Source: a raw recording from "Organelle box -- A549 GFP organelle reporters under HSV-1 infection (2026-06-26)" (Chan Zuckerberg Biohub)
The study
Live A549 human lung adenocarcinoma cells, each well carrying one GFP-tagged organelle marker, are left uninfected or given mCherry-tagged herpes simplex virus 1 (HSV-1) at MOI 3 and imaged on a spinning-disk confocal.

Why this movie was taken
It is one field of a collection pairing organelle reporters with infection; nobody chose it for what it shows. With this marker there are 32 infected fields (wells B3, C3) and 9 uninfected fields (well A3); fields of one well may overlap. Virus was added at 0 h. Four panels of the same field: top left, GFP-tagged SLC3A2 (plasma membrane marker), a maximum projection that may not span the cells' whole depth; top right, label-free phase, one plane; bottom left, viral mCherry, which fills infected cells, one plane; bottom right, Hoechst (DNA), one plane. Seven frames at 0, 3, 6, 9, 12, 15 and 18 h; 0.352 µm per pixel. Cells can move, divide or detach unseen between frames. Fluorescence is shown at gamma 0.7 with fixed contrast, and the brightest parts can saturate. Bleaching, drift and focus are not corrected.

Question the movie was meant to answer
What, if anything, happens to the SLC3A2 signal, cell shape, nuclei and viral mCherry over 18 h after virus is added?

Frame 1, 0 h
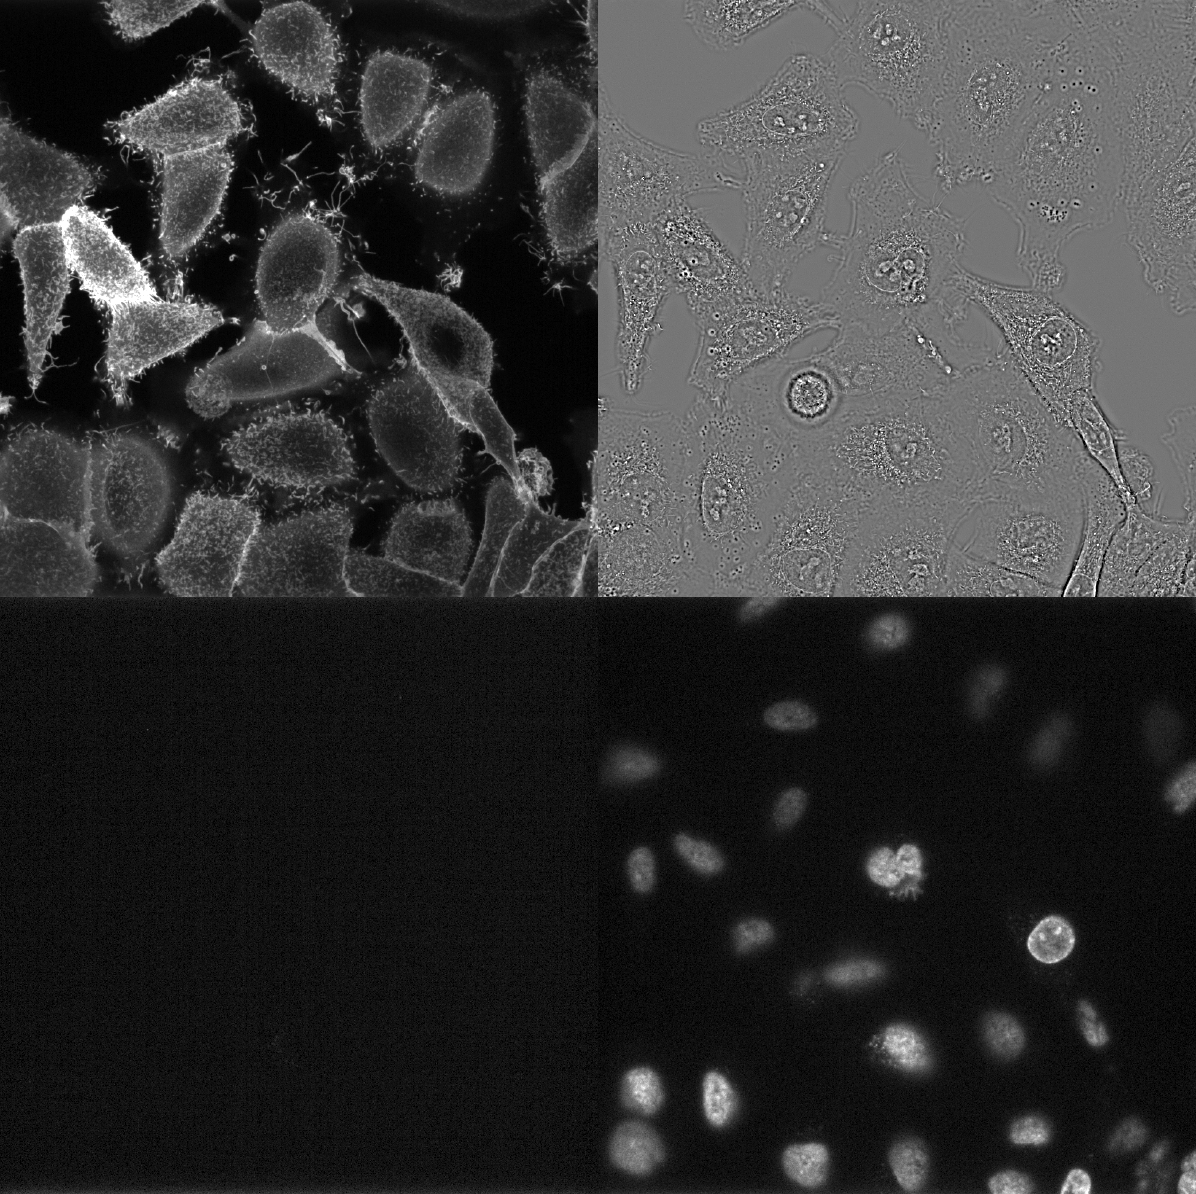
These are A549 cells, a lung adenocarcinoma line, at the moment HSV-1 is added. SLC3A2 (CD98hc) is a single-pass glycoprotein that escorts amino acid transporters such as LAT1 to the plasma membrane and binds integrins, so its GFP tag outlines the cell surface. From other work, HSV-1 fuses with host membranes, sends its capsid to a nuclear pore, and expresses its genes in waves while suppressing host mRNA; DNA replication compartments then push chromatin aside and the cell often rounds up. The movie tests whether surface membrane, shape and nuclei change as viral mCherry appears.

For now the cells look uninfected: no mCherry rises above background, as expected before viral genes have been expressed. SLC3A2 covers short, microvillus-like projections and concentrates where neighbours touch, with its level varying between cells. Many cells are flat and well attached, spreading in phase beyond their SLC3A2 outline, probably because the projection misses their thin basal edges. Fine SLC3A2-positive threads between cells may be retraction fibres or filopodia.

Most nuclei are oval with visible nucleoli. The exceptions, a lobed nucleus with small DNA fragments and one compact round cell with little Hoechst signal, predate any viral effect and probably reflect division errors and a dying cell, respectively.

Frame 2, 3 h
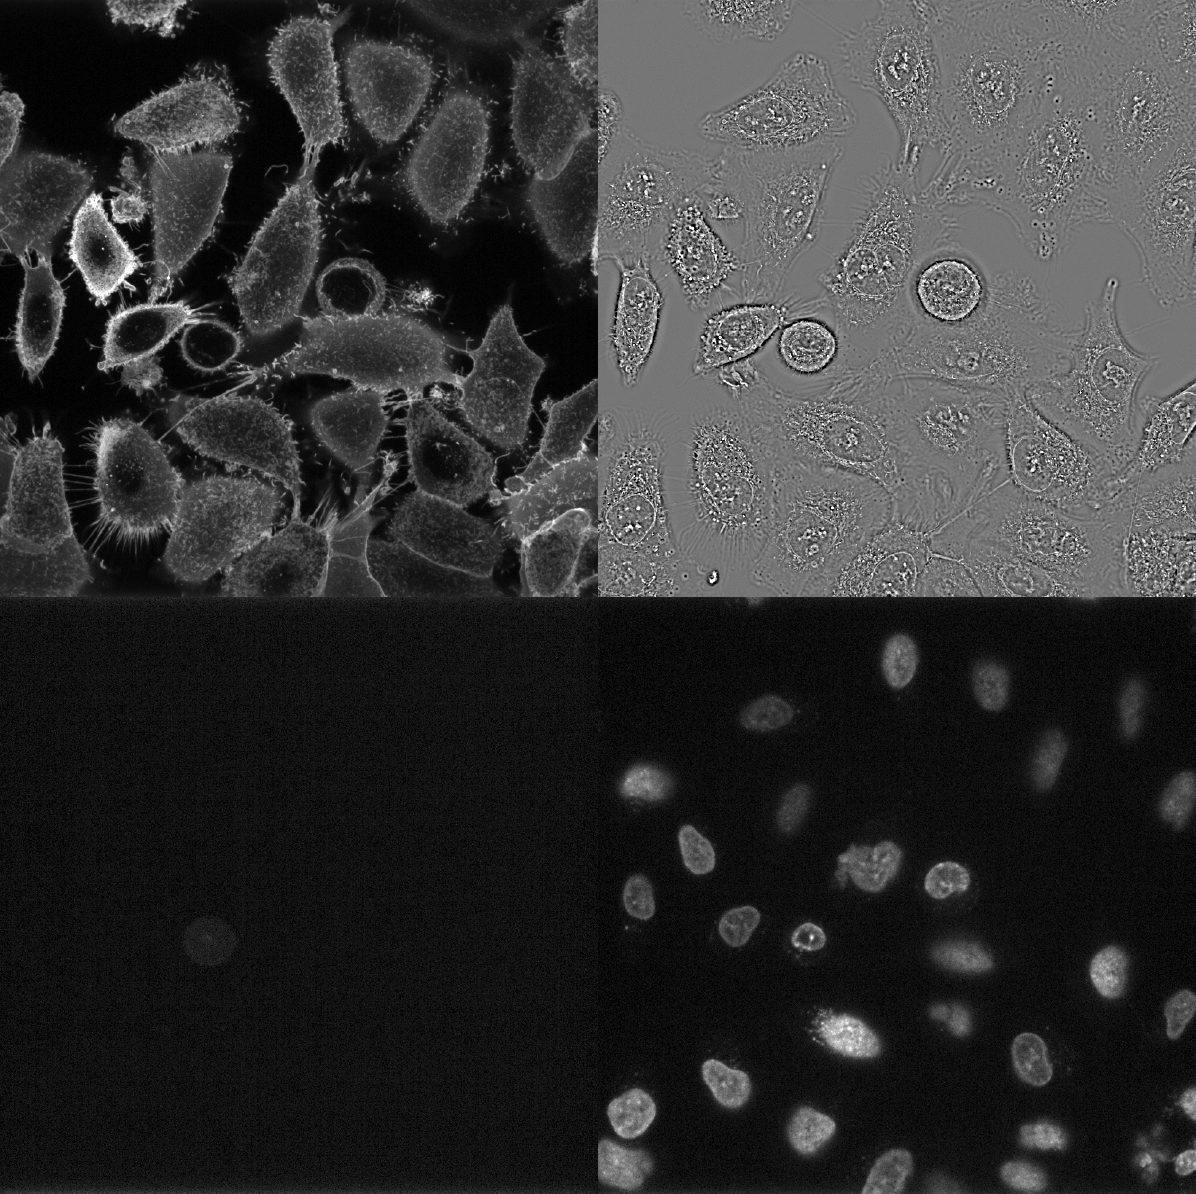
A first cell may now be making viral protein, while several others are pulling in their edges and loosening contacts. Faint mCherry fills one rounded cell with a small nucleus and condensed DNA spots. It may be the compact round cell from 0 h, slightly displaced; if so, viral expression would weaken the dying-cell reading, although a dying cell's autofluorescence could also give so weak a signal.

A second round cell has no detectable mCherry, and its DNA lies mostly at the nuclear rim rather than in mitotic chromosomes. Early infection below detection or stress could explain it.

Elsewhere, the SLC3A2-bright cells have separated, and a cell near the lower left trails a comb of straight SLC3A2-positive threads, probably retraction fibres still anchored to the substrate. SLC3A2 stays at the surface; the hollow centres probably mean taller cells exceed the projection's depth. Migration could cause some of this retraction, and most nuclei remain oval.

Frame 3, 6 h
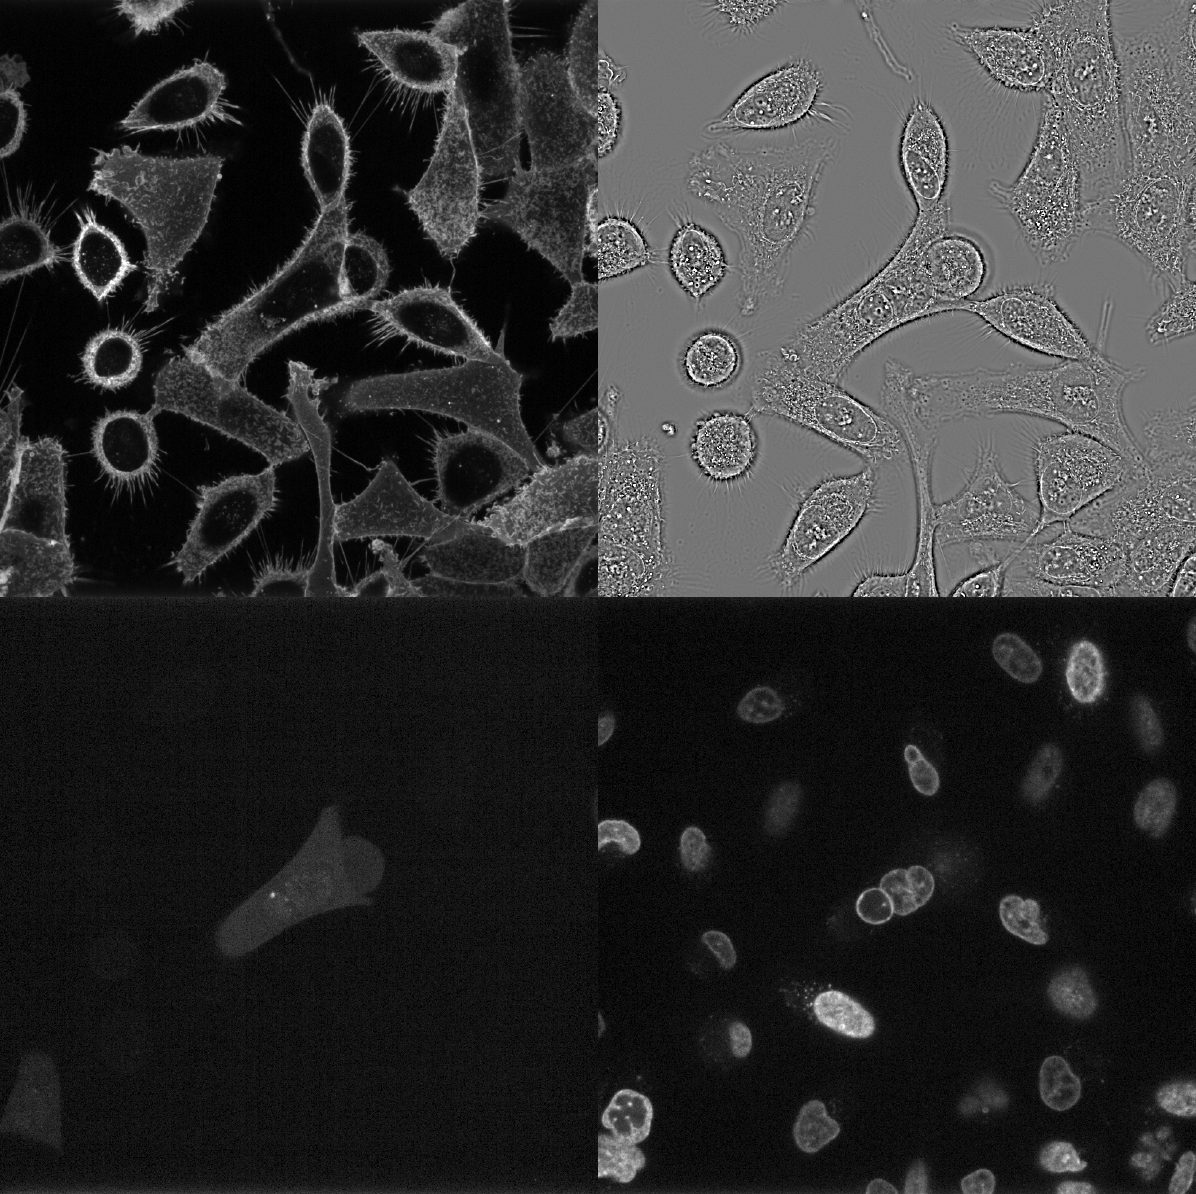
Infection is now clearly under way but uneven. Low mCherry fills a branched central cell, the round cell against it and a cell at the lower left, with traces in several others. The branched cell carries the lobed nucleus seen since 0 h plus a separate ring-like one. That ring resembles the nucleus of the mCherry-positive round cell of 3 h in its bright spot and DNA content; that cell, next to the lobed one, is no longer found as a separate cell. The two have possibly merged, although a lobe pinching off or unseen movement could look the same.

The lower-left nucleus, nearly even at 3 h, now has chromatin around dark voids, as expected if replication compartments are expanding. The cell above the branched one already has a rim-like nucleus with no detectable mCherry.

Retraction has outpaced the reporter. Many cells narrow or round up, and SLC3A2-covered area falls from about 78% to 60% of the field; uninfected fields spread over the same hours, so early viral products loosening adhesion and actin are a likelier cause than general stress. The comb-trailing cell has probably become one of the spiky round cells, its nucleus pushed aside. SLC3A2 stays on microvilli and retraction fibres; the brighter rims probably reflect steeper, folded membrane rather than new protein.

The unlabelled round cell from 3 h is probably the mCherry-positive one now beside the branched cell, favouring early infection. An SLC3A2-rich border still separates that pair, arguing against complete fusion.

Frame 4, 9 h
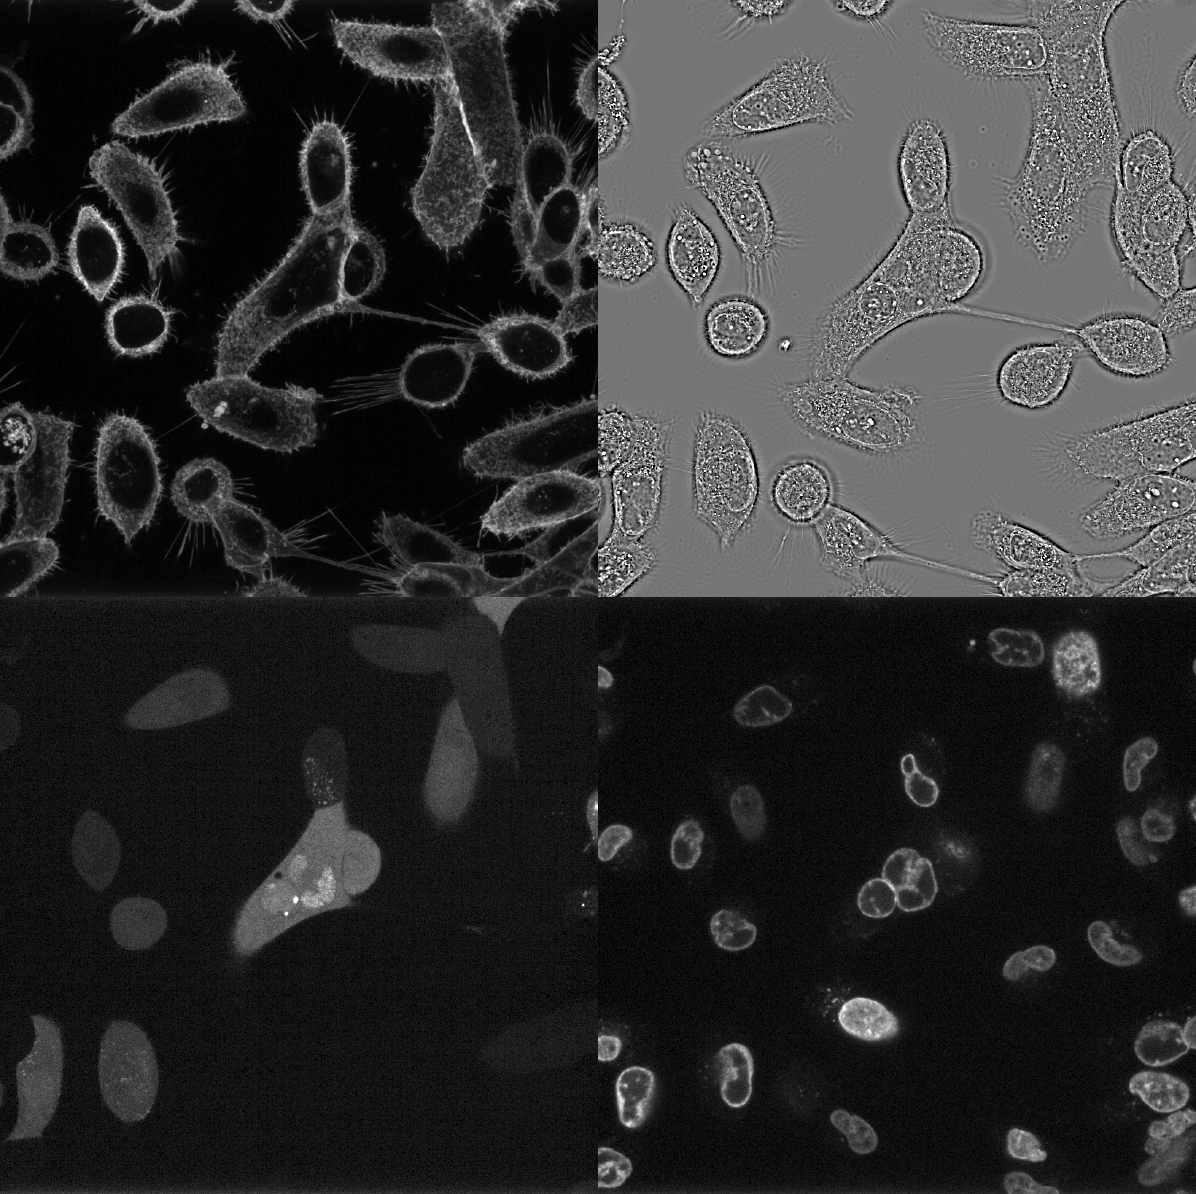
Infection has moved from a few cells to many, and viral expression is accelerating. About fifteen cells, counting those cut by the field edge, now contain mCherry, and the branched cell has brightened strongly. Its densest mCherry patches overlie its nuclei, whose DNA has become more rim-like in the lobed parts too, consistent with viral protein accumulating in replication compartments. The cell above it has only faint mCherry with puncta, of uncertain origin.

Chromatin is also marginating in several other nuclei, including some with no detectable mCherry, so remodelling probably begins before the reporter is visible. The bright nucleus just below the branched cell stays filled with DNA and its cell unlabelled, consistent with late or absent infection.

Retraction has spread: the flat triangular cell has narrowed, the broad sheet at the right has collapsed into a cluster, and rounded cells trail fibres and tethers. SLC3A2 still outlines them all, but bright internal clusters in two cells suggest endocytosed or folded membrane; neither has detectable mCherry yet, so the clusters either precede the reporter or are not viral.

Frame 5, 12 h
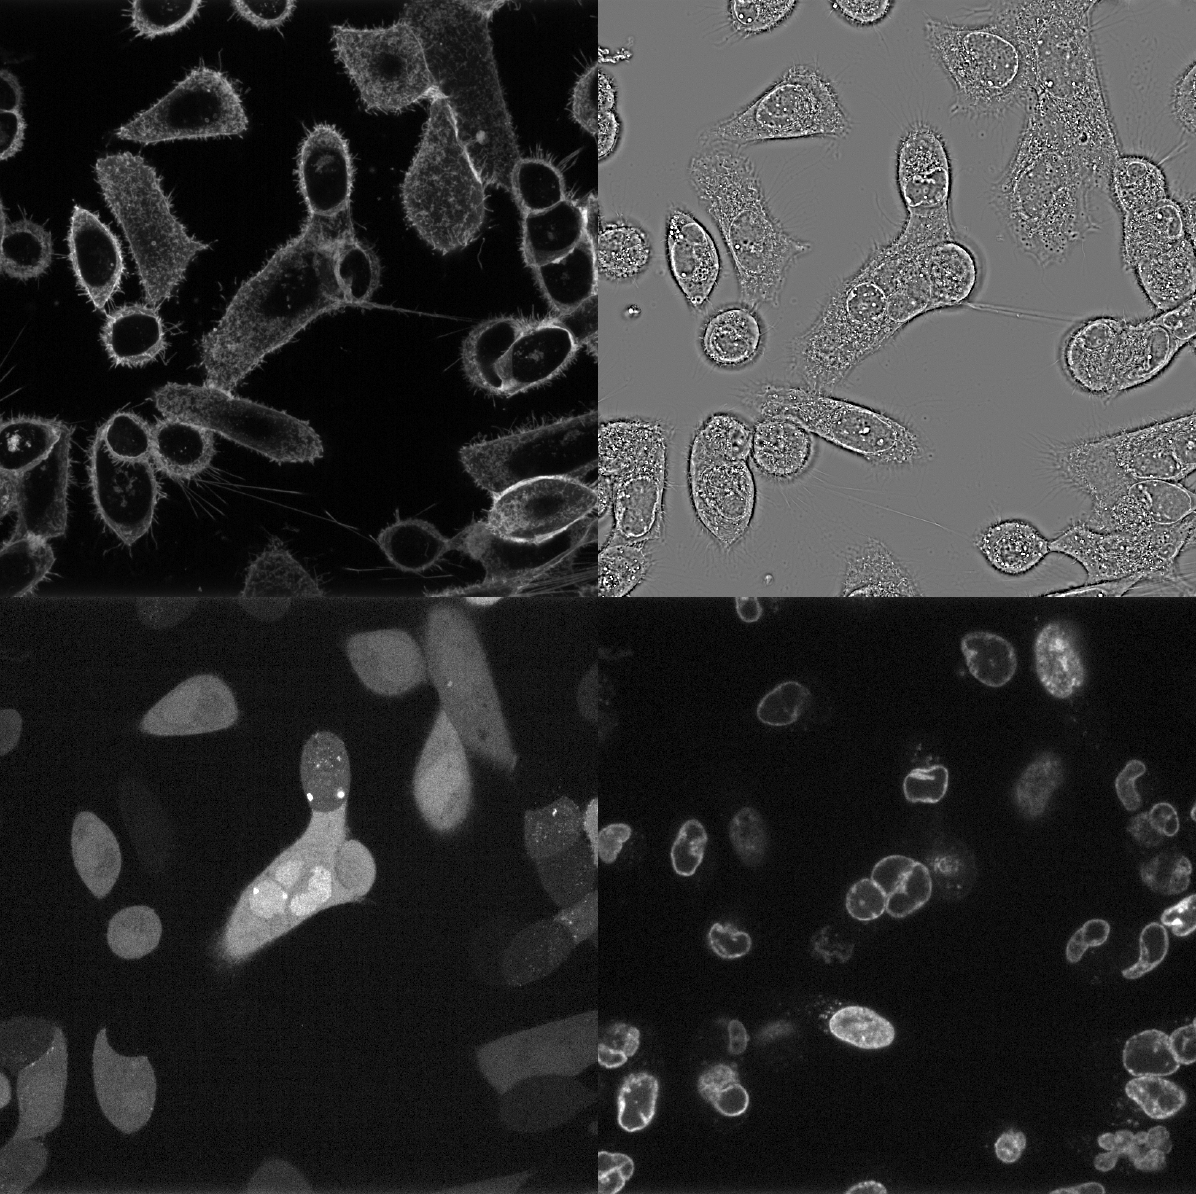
Viral expression is rising in most of the cells already labelled and appearing in new ones, and in the branched cell it is increasingly nuclear. There mCherry now fills much of the DNA-poor interior of the nuclei, as expected if viral replication compartments have expanded and merged. The upper-centre nucleus has become a larger, rounder shell with marginated chromatin. The cell above the branched one has brightened, and its puncta now include two large foci near its base, possibly protein aggregates.

The 9 h idea that chromatin margination precedes the reporter does not hold for every cell: two mCherry-positive cells at the upper right still have DNA-filled nuclei. The unlabelled cell with the bright nucleus also shows no margination, and its SLC3A2 clusters are no longer evident.

Retraction is partly reversible, since the narrowed triangular cell at the left and an upper cell have re-spread. Two cells without detectable mCherry now press against the oval infected cell, one indenting it; SLC3A2 still separates them, arguing against fusion. The many-lobed nucleus at the lower right is probably the fragmented one seen there since 0 h, so its lobes reflect an earlier division error or death rather than the virus.

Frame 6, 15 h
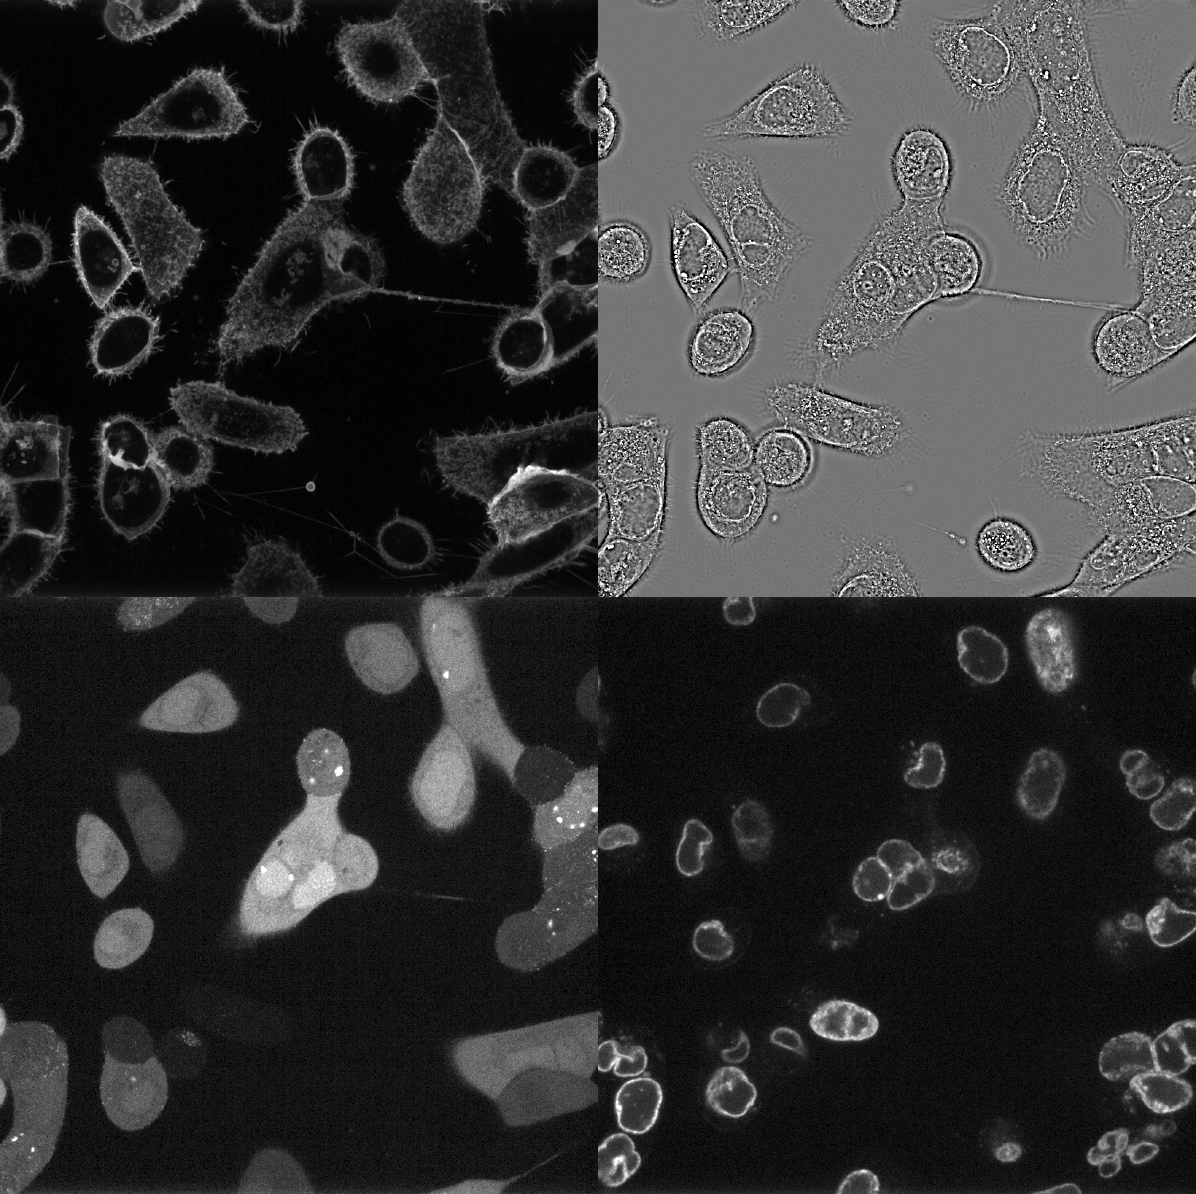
Infection is now reaching more of the unlabelled cells, and infected nuclei are swelling: the median nuclear outline has grown by roughly a quarter since 9 h, as expected if replication compartments are filling them. The bright-nucleus cell below the branched one has gained very faint mCherry, and dark voids have opened in its formerly DNA-filled nucleus, supporting late infection, perhaps by virus from neighbours. The two cells pressed against the oval infected cell have also become faintly positive, one with granules that could be viral assemblies or endocytosed material.

Expression has risen in most labelled cells, with large foci appearing in the right-hand cluster. One of the two upper-right nuclei has become rim-like after mCherry appeared; the other still holds much internal DNA.

SLC3A2 still outlines cells but has gathered into internal patches in the branched cell and at the oval cell's contact, suggesting internalised or folded membrane. The membrane between the branched cell and its round partner now looks ragged. Their cytoplasmic mCherry has been nearly equal since 9 h, so the match is no sign of a new merger, but fusion is less firmly excluded. The branched cell's tether now carries mCherry, showing that it contains cytoplasm.

